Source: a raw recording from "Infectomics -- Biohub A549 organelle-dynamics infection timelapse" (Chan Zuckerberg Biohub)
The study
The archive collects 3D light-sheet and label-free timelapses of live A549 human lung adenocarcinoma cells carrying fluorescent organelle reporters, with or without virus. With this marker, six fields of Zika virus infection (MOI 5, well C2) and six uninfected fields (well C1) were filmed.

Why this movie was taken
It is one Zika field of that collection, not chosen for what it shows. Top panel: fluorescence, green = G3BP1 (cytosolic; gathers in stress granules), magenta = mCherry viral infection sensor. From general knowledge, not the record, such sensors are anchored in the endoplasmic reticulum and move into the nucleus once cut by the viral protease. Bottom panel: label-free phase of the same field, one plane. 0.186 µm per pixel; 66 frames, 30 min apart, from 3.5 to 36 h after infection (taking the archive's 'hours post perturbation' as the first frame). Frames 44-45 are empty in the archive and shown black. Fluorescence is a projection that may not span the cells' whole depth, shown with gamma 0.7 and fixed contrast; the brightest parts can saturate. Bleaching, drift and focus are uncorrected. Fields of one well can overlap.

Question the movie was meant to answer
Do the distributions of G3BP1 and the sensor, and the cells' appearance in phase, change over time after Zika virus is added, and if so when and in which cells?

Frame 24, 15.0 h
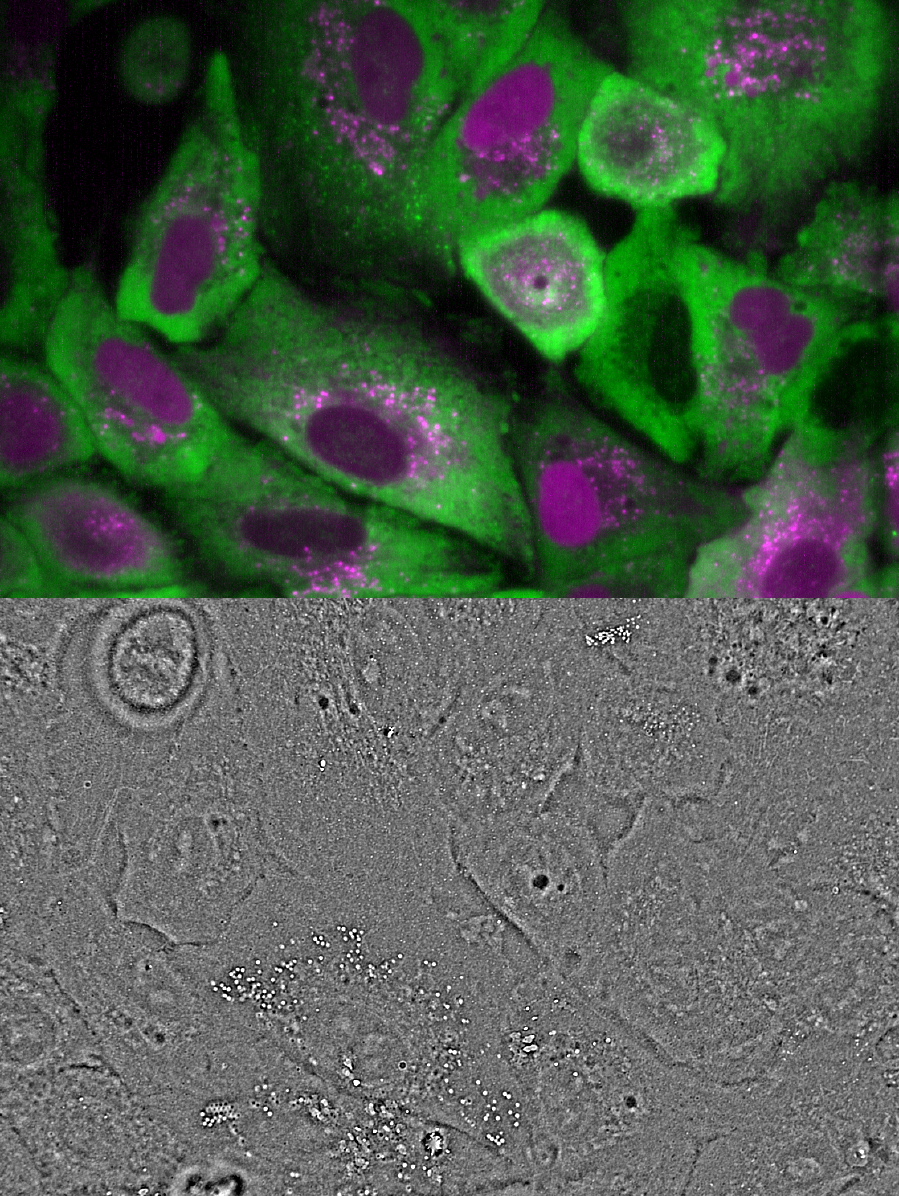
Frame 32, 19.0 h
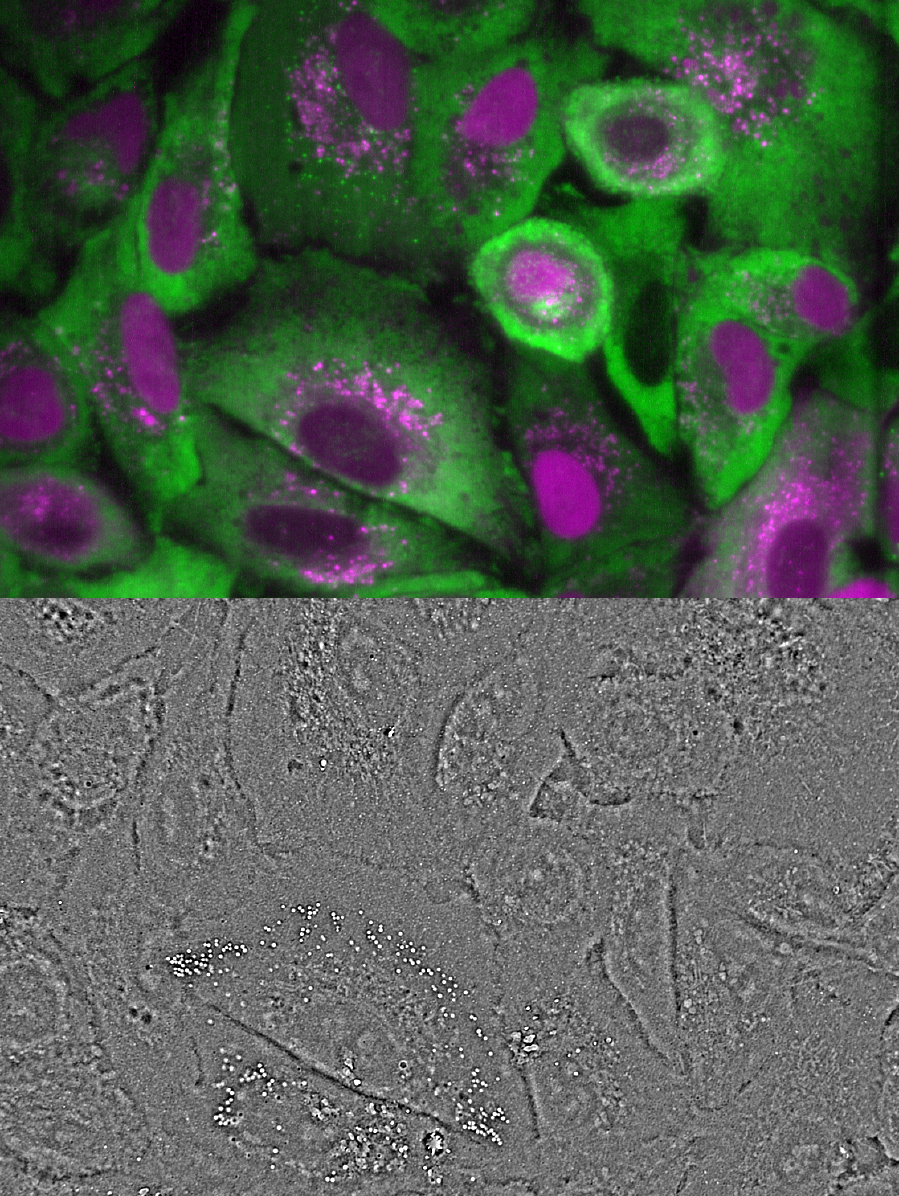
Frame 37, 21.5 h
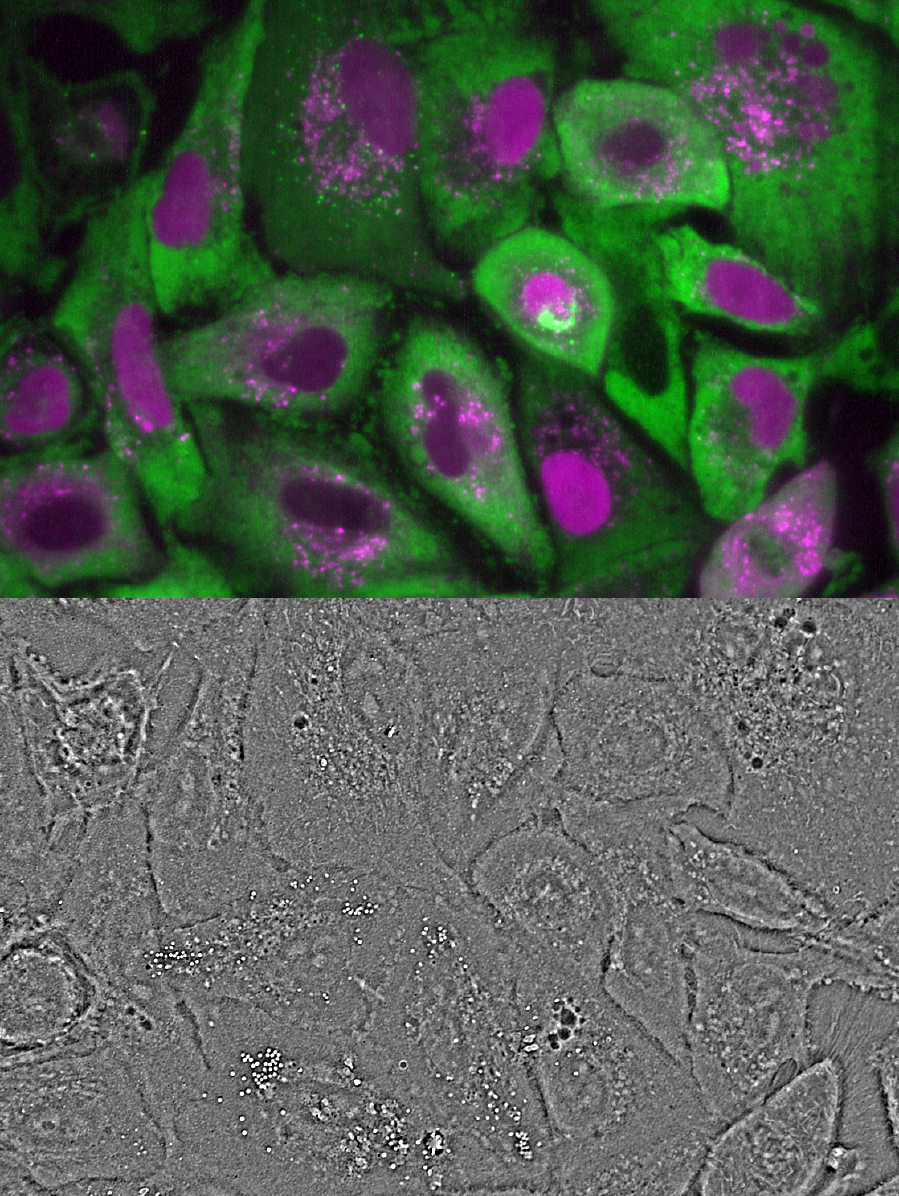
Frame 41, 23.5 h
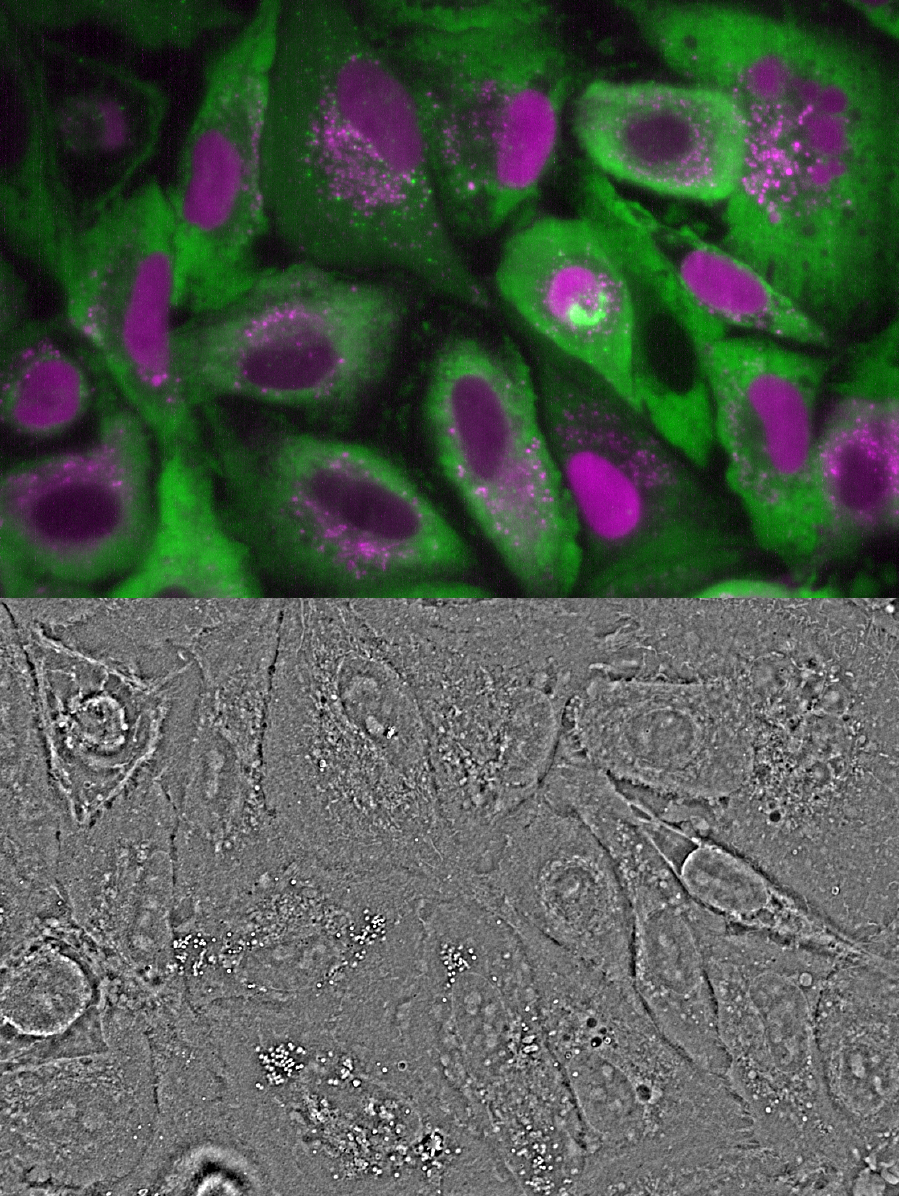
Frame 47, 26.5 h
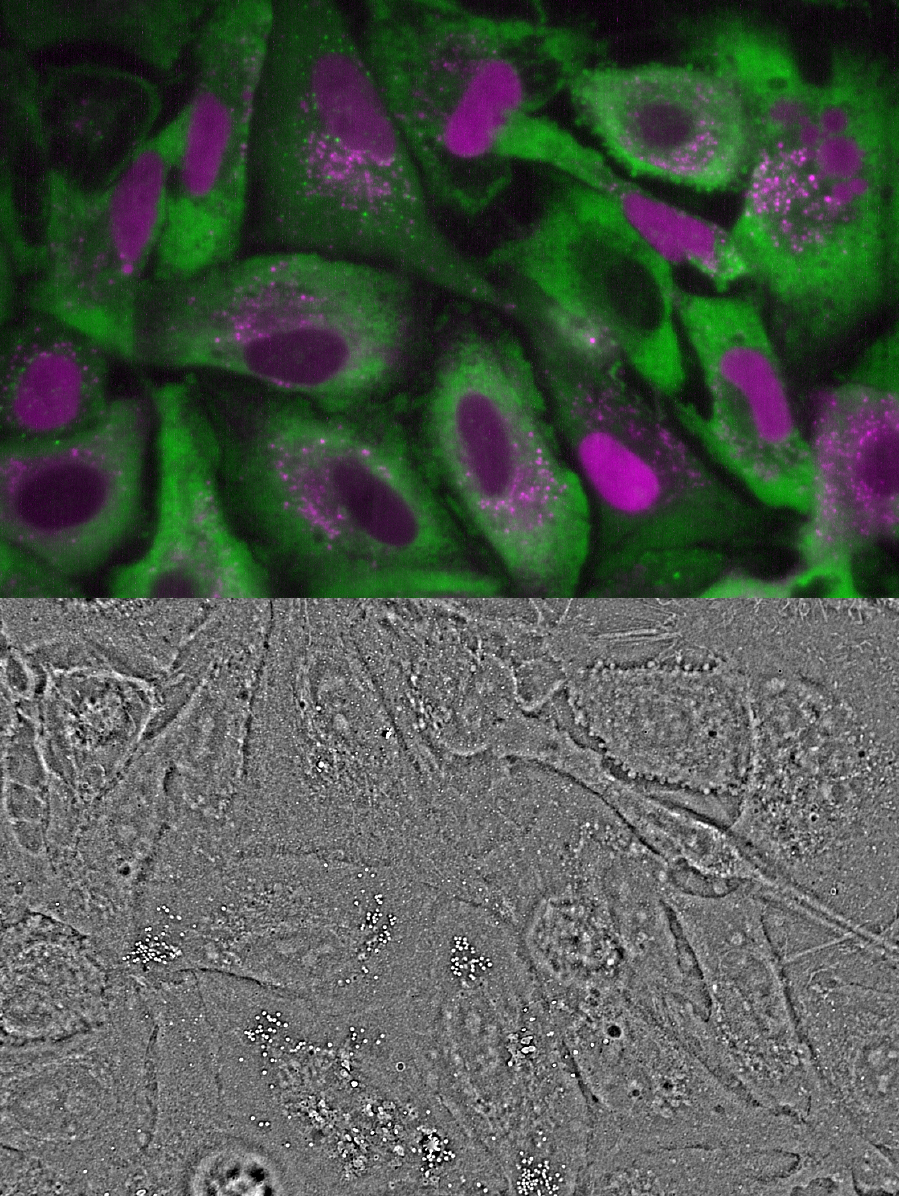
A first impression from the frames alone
A vacuole-like void collapses where a G3BP1 patch is forming, and the patch later becomes a long-lived crescent. Frames: a round G3BP1-free void matching a phase-dark body appears by 14.5 h and is gone by 16.5 h. A patch bright in both G3BP1 and sensor already lies beside it at 14.5-15.5 h. Nuclear sensor then rises (15-19 h), and from about 19.5 h the patch sharpens into a crescent against the nucleus that lasts to at least 24.5 h. The notes treat the void and the crescent separately, but their closeness in place and time suggests one process. Known from other work: stress-granule proteins can assemble at damaged endolysosomal membranes and help to plug them. Inference: the crescent may have started as a G3BP1 response to a leaking vacuole or lysosome. A replication site, or an aggresome-like body at the centrosome, is also possible.

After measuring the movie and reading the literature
Crescent's patch was there before the bubble
In one Zika-exposed lung cell, a stress-granule protein brightens beside the nucleus, a small bubble comes and goes next to it for about two hours, and the protein later condenses into a bright crescent; because the brightening began before the bubble, the bubble probably did not start it, but what the crescent is remains untested.

Untested first: no viral, ER, lysosome-damage or centrosome marker and no z-stack was available, so neither the crescent's identity nor contact between void and patch in depth can be settled.

One compact cell in a Zika-infected well gathers G3BP1 beside its nucleus, condenses it into a crescent, and is then lost. The first reader proposed that the crescent began at a leaking vacuole. The parts are real; the proposed origin is not supported.

The vacuole is clear. In frames 23-26 (14.5-16 h) a hole about 2.3 µm wide in both fluorescence channels matches a phase-dark body. It is a remnant at 16.5 h and gone at 17 h. One phase plane cannot separate rupture from shrinkage or movement.

The patch is older. Juxtanuclear G3BP1 over its surroundings is 1.2 at 9 h and 1.4-1.7 from 10.5 to 14 h, before the void. Against me, it goes from 1.66 to 1.86 as the void appears, part of the rise is dimming elsewhere, and the faintest values could be cell thickness. Void loss brings no jump. At 19.5 h puncta appear across the cell; as they decline the crescent sharpens and reaches 32 µm². Sensor is enriched only in the early patch. Nuclear sensor rises clearly from 14-16 h, after the patch is present.

Other cells partly separate the two. Juxtanuclear clusters form in three more sensor-positive cells, in two of three other Zika movies. One is cleanly void-free, its large vacuoles opening hours later. The second is unclear: its mother held a dark dot, and division and black frames hide the onset. In the third, large peripheral vacuoles open as the cluster rises, though it does not line them. The void-bearing neighbour makes no crescent. Sampled frames of two uninfected movies show no cluster. All Zika fields share one well, and most sensor-positive cells, not counted, show no crescent.

Published work offers an ordinary reading. G3BP1 colocalises with Zika dsRNA in fixed Huh7 cells (PMC6613768); Zika compartments merge beside the nucleus from 16 h (PMC10754076); A549 cells gather them at the centrosome (PMC13288479). Endolysosomal plugs peak within 20 minutes (PMC10686833). I infer G3BP1 in or around such a compartment at about 60%, with merged stress granules or RNase L bodies next (22%). The size is below published main compartments and the sensor is not enriched, both against it. What may be new is only the live build-up, followed in full in one cell.

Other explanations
1) G3BP1 plug on a leaking endolysosome (first reader): about 8% as origin of the crescent. For: patch and void centres are 12-16 px (2.2-3 µm) apart in projection; patch/ring goes 1.66 to 1.86 as the void appears; C clusters as vacuoles open; B's mother had a dark dot. Against: patch predates the void in 1 of 1 cell; no jump at void loss (1.91, 2.06, 2.05); the puncta burst comes about 3 h later, whereas published recruitment peaks within 20 min of damage; A clusters without a void; the void-bearing lower neighbour and one vacuole-rich uninfected cell form no crescent, though neither void is known to be leaking. 
2) Coalesced stress granules or RNase L bodies: about 22%. For: puncta decline as the crescent grows; A549 cells make G3BP1-positive RNase L bodies after dsRNA. Against: the patch exists 8 h before the puncta; scattered puncta in other Zika cells do not all become crescents. May coexist with the lead. 
3) Thickness or projection: about 5% for the crescent, quite possible for the faint 9-12 h patch. Against for the crescent: sharp edge, ratio near 3, no matching sensor enrichment. Projection could also create the apparent void-patch contact. 
4) Display: green saturates in the crescent, so its height is a lower limit; gamma was undone for the ratios. Black frames 44-45 hide how this cell ended and how B's cluster began. The void shows in three channels, so it is not an image artefact. 
The remaining 5% is other identities.

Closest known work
Nearest: PMC6613768 (opened in passages): fixed Huh7, Zika MOI 5, 1 day; G3BP1 diffuse in mock, strongly colocalised with dsRNA and with E in infected cells, and in replication-complex fractions. Same protein, virus and time; other cell type, no live sequence. Left as new: only the live, hours-long build-up in A549, without proof that it is the same structure. 
PMC13288479 (opened in passages): A549, Zika/WNV; replication vesicles cluster asymmetrically at the centrosome as a vimentin-caged aggresome. Same cell, virus, position; G3BP1 shown only as WNV stress granules in the passages read. 
PMC10754076 (opened in passages): live Zika compartments form at many sites and merge perinuclearly from 16 h, 50-300 µm²; ours is 12-32 µm². ER marker, not G3BP1; HeLa in the time-lapse. 
PMC10686833 (opened in passages): stress granules plug damaged endolysosomes, peak within 20 min of LLOMe; timing and form differ. 
PMC10830107 (opened in passages): G3BP1 condenses Zika/WNV RNA; A549 RNase L bodies. 
PMC9640912 (abstract opening only): live dengue protease reporter with ER remodelling.

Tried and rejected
An automatic detector of compact G3BP1 patches found cell edges and rims in uninfected fields too (132 and 309 hits; 373-532 in Zika), so its counts were dropped and absence in controls rests on viewing sampled frames. The void metric in the neighbour's region mixes cell edge and dark bodies (99th percentile/median G3BP1 up to 2.9 at 12.5 h), so it cannot exclude a brief local response there; absence of a crescent is by eye. In cell C the fluorescence dip reached -0.59 at 18 h with normal phase (0.38), so that metric alone does not identify voids. Patch tracking in B jumps between sub-patches (ratio 2 to 6). Nuclear sensor at 15.0-15.5 h is unreliable. My earlier statements of 'no step' at the void and of no prior dark body in cell B were too strong and are withdrawn. Searches on Zika vacuolisation and live flavivirus G3BP1 gave nothing closer.

